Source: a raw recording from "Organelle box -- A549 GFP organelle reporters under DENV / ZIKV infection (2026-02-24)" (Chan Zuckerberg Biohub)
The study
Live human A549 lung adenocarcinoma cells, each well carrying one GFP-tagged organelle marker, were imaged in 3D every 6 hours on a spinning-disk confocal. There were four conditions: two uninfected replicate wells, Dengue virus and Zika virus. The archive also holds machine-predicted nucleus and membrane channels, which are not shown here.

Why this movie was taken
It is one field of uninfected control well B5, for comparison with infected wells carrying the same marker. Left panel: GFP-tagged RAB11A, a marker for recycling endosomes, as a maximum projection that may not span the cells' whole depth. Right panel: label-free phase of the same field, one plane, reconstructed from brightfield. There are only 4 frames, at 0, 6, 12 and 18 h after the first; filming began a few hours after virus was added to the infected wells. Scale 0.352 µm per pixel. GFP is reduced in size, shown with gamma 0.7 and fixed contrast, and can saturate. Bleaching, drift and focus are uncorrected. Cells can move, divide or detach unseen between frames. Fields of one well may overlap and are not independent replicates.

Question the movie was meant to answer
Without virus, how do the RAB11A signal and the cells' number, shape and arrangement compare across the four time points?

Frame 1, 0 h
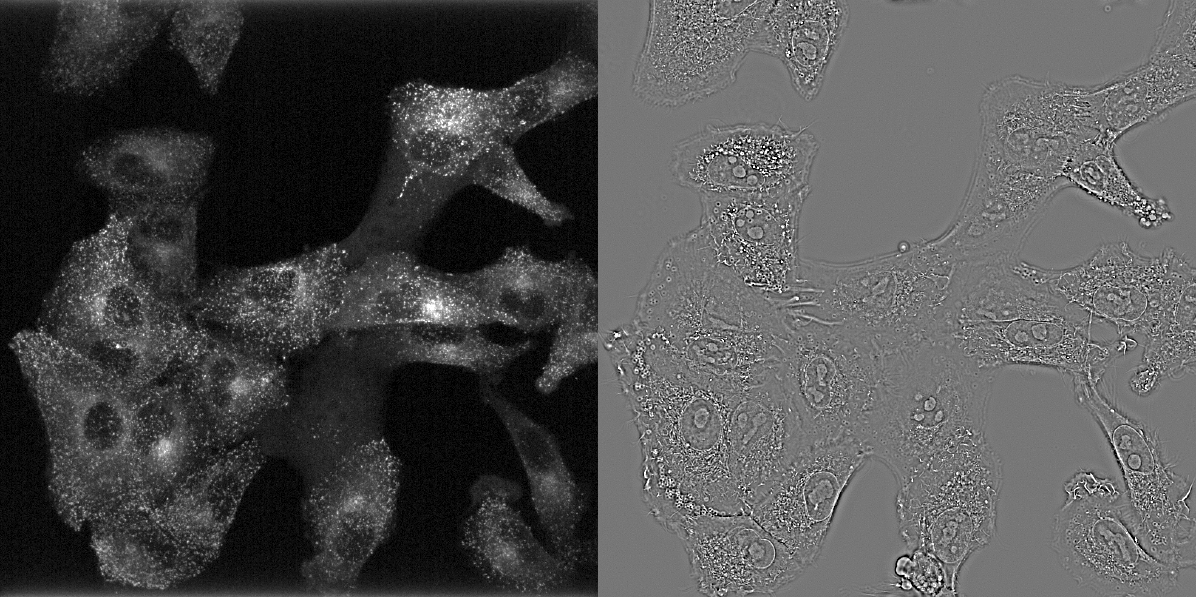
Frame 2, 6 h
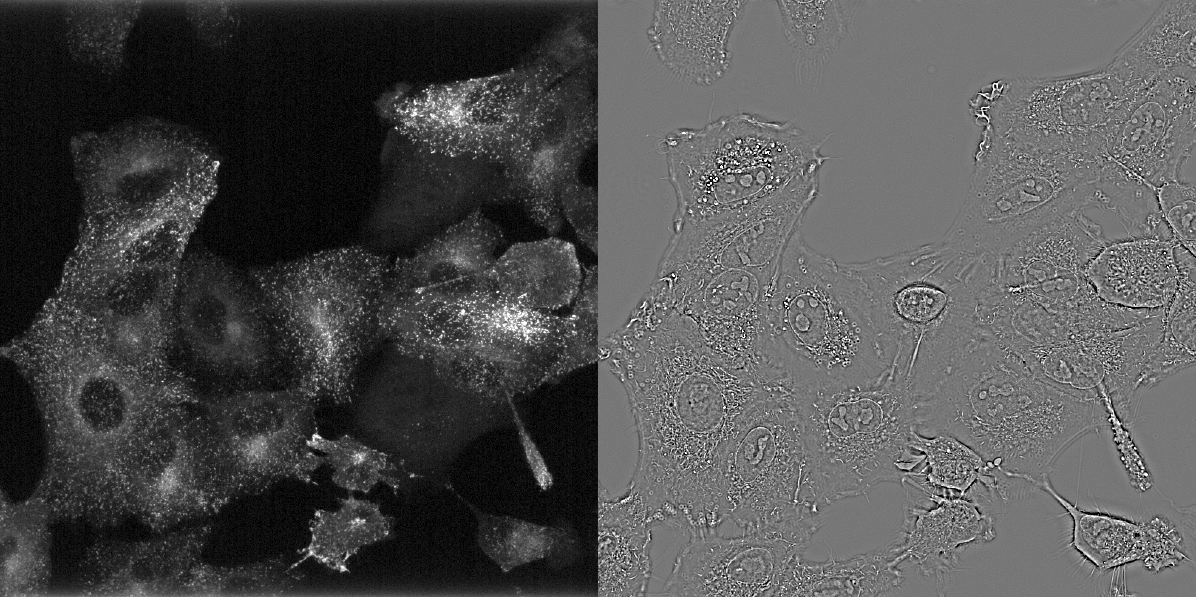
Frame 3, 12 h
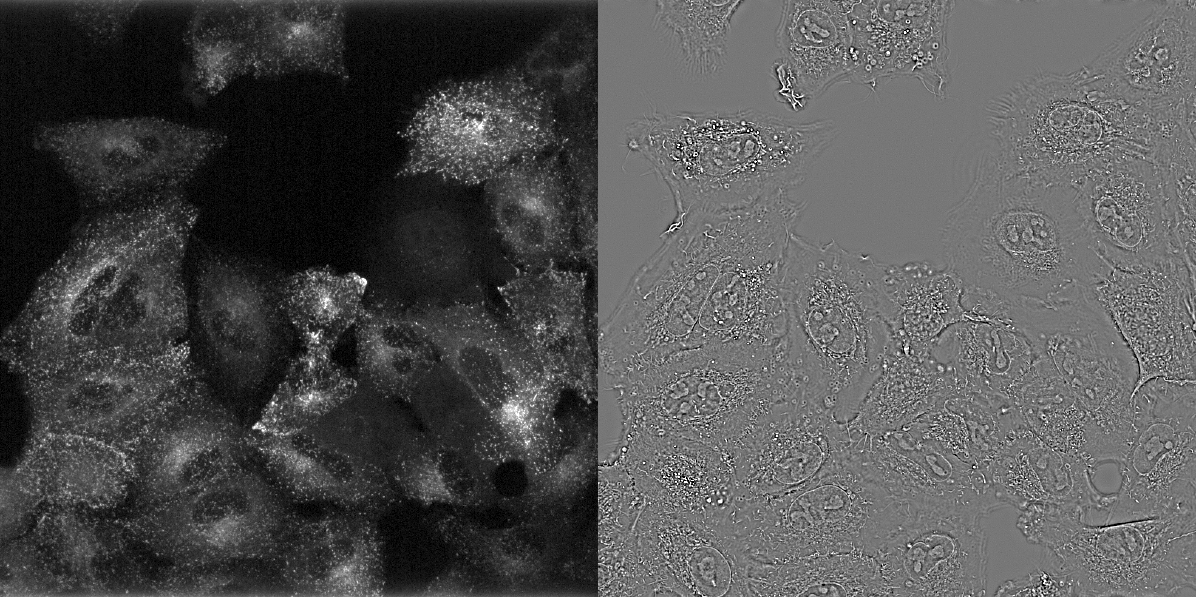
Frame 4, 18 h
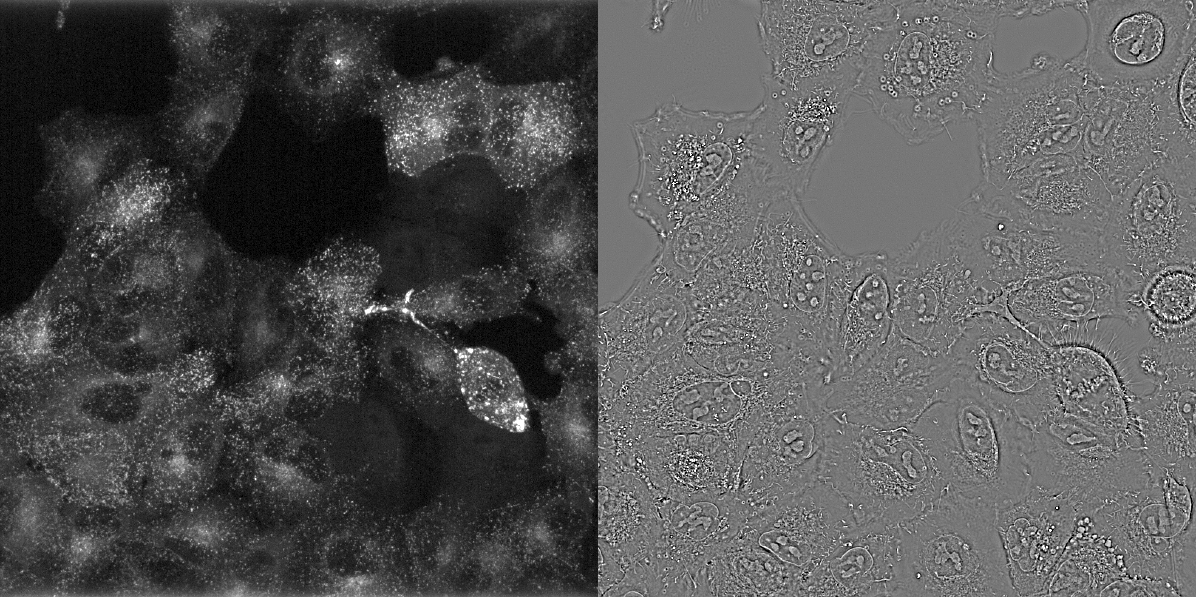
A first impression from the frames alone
A probable metaphase cell keeps a long branched tail whose far end holds some of the brightest RAB11A in the field. The cell has contracted, bristles with fibres and shows a granular bar across its middle in place of a nucleus, yet it is not round and still carries a branched process. RAB11A is very bright at the distal branches and dimmer along the thin connecting segment. Inside the body, the brightest cluster lies at the end opposite the tail. Cells are known to keep retraction fibres when they round for mitosis. A concentrated recycling-endosome marker at the far end of a thick branched process is less expected. It could be endosomes stranded as the margin withdrew, membrane kept to guide respreading, or folded membrane that looks bright because it is thick and saturated. The uneven placement could give two daughters unequal shares of RAB11A. The mitotic stage and any unequal inheritance are inferences.

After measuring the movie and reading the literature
A dividing cell's tail stays full of RAB11A
One human lung cancer cell with its chromosomes apparently lined up to divide still has a long branched tail whose far branches are packed with RAB11A, a marker of membrane-recycling compartments; no other dividing cell we found had a tail loaded in this way.

Several needed tests cannot be run here: there is no membrane or DNA marker, no unclipped z-stack, and no film of this cell before or after. One available test came out partly against a general rule: a mitotic cell in the Dengue well has smooth GFP with no bright margin, and in another tailed metaphase cell the far tail is dim and the brightest spot is beside the plate.

What is seen is one cell at 18 h. Its nucleus is replaced by a knobbly bar, its free edge carries retraction fibres, and it is lens-shaped, about 36 x 21 um. Metaphase is the likely reading. A process of about 37 um leaves one tip as a thin stalk and forks. GFP-RAB11A is clipped in four places on the fork and arms and mostly 0.12-0.35 along the stalk, while the phase width changes only about twofold. Phase links the stalk to the cell. The GFP link is weaker, since on one side it is no brighter than the neighbour's puncta.

The frame's brightest cluster is at the opposite tip. It and the tail base lie 17.1 and 16.2 um from the plate in opposite directions, as if the spindle were aligned between two anchor points; retraction fibres are known to guide spindles (PMC7614879). The halves of the body do not differ robustly, 1.13-1.64, so unequal inheritance is not supported.

Some local RAB11A spot at a retained corner, edge or tail base occurs in 4 of 5 mitotic cells with usable GFP, found by eye: clear in this cell and in a prometaphase cell in the same well, weaker in two. Far-end loading of a tail occurs in 1 of 2. Overall rim enrichment is absent in both tailed cells (1.01, 0.98) and present in the two others measured (1.23, 1.28). A non-mitotic-looking process is also bright at its tip and dim at its neck. The modest conclusion is that RAB11A-bearing membrane can stay in retained processes through mitotic entry. Whether this is endosomes or surface membrane, and whether mitosis matters, is untested.

Projection could place a neighbour's puncta on the process, and clipping can merge puncta, but neither readily makes a branched pattern that matches phase. The nearest opened paper, PMC7619237, reports unrounded divisions with polarised Rab4 endosomes. What is left as new is RAB11A at the far branches of one metaphase tail. No paper accompanies the record.

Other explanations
1) Folded or crowded surface membrane carrying RAB11A (about 35%): for, arms almost continuous and clipped, no membrane channel; against, separate beads at 19.5, 21.5 and 28 um and a GFP drop larger than the twofold narrowing. 
2) Neighbour's process or detached remnant crossing here (about 10%): for, stalk GFP not above background on the neighbour's side; against, continuous phase stalk into the cell tip and dim neighbours. 
3) Not mitotic (5%): against, bar, no nuclear rim, retraction fibres. 
4) Body clusters are spindle-pole endosomes (25%): known for RAB11 (PMC4756281); against, about 17 um from the plate, at the cell's tip. 
5) Unequal inheritance (5% shown here): ratio 1.13-1.64 depends on the line, no division filmed. 
6) Ordinary retracting-process RAB11A unrelated to mitosis (about 50%, compatible with the best account): main f2 process, DENV_0 f3 bright process. 
7) Projection or clipping: a maximum projection can superimpose cells at different depths and place a neighbour's puncta on the process; it does not sum thickness. Clipping and gamma hide peak heights and can merge puncta. They are unlikely to create the whole branched pattern, which matches the phase process.

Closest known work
Nearest: PMC7619237 (opened, text passages): mesenchymal-like cells dividing without rounding keep membrane processes; Rab4 recycling endosomes stay pre-polarised and are shared unequally. Same: unrounded mitosis with processes, recycling endosomes unevenly placed. Differs: Rab4, other cell types, no Rab11 match, no tail-end store in passages read; human endothelial cells in ordinary 2D culture rounded. Left as new: RAB11A at the far branches of one unretracted metaphase tail. 
PMC7614879 (opened): retraction fibres persist, position the spindle, guide respreading. Differs: thin fibres, no recycling marker in passages read. 
PMC4756281 (opened): RAB11 endosomes at spindle and poles. Differs: not at tails. 
PMC12852427 (opened): peripheral mitotic structures with Rab11 in NRK cells, proposed membrane reservoirs. Differs: spheres in the body, no retraction-fibre match. 
PMC7808676 (opened): mitotic receptor storage in RAB7/RAB11 compartments in asymmetric founder-cell division. Differs: organism, no tail. 
PMC6597755 (abstract only): MARK2 at mitotic retraction fibres. 
PMC12227070 (abstract only): Rab25 vesicles at the periphery drive protrusion.

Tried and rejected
Unequal inheritance: ratio 1.13-1.64 with a 5 px shift. General rim enrichment in mitotic cells: rim/core 1.01 (main), 1.23 (uninfected2_8), 0.98 (uninfected1_2), 1.28 (uninfected1_7); fraction of top 5% pixels in the 3 um rim 0.51, 0.74, 0.53, 0.92 against rim area 0.42, 0.34, 0.50, 0.38 (hand outlines); so not general in the tailed cells. Fifth mitotic cell, DENV_0 f3: smoothed maximum 0.19, no edge spot. Uniqueness of brightness: many larger bright patches in six movies are interphase; the tail arms are not among the 16 largest. Round cells in main f4 carry too little GFP to test. Backward tracking not attempted across 6 h gaps. The mitotic cells were found by eye, not by a blind or exhaustive census. Last literature search refused, quota spent.

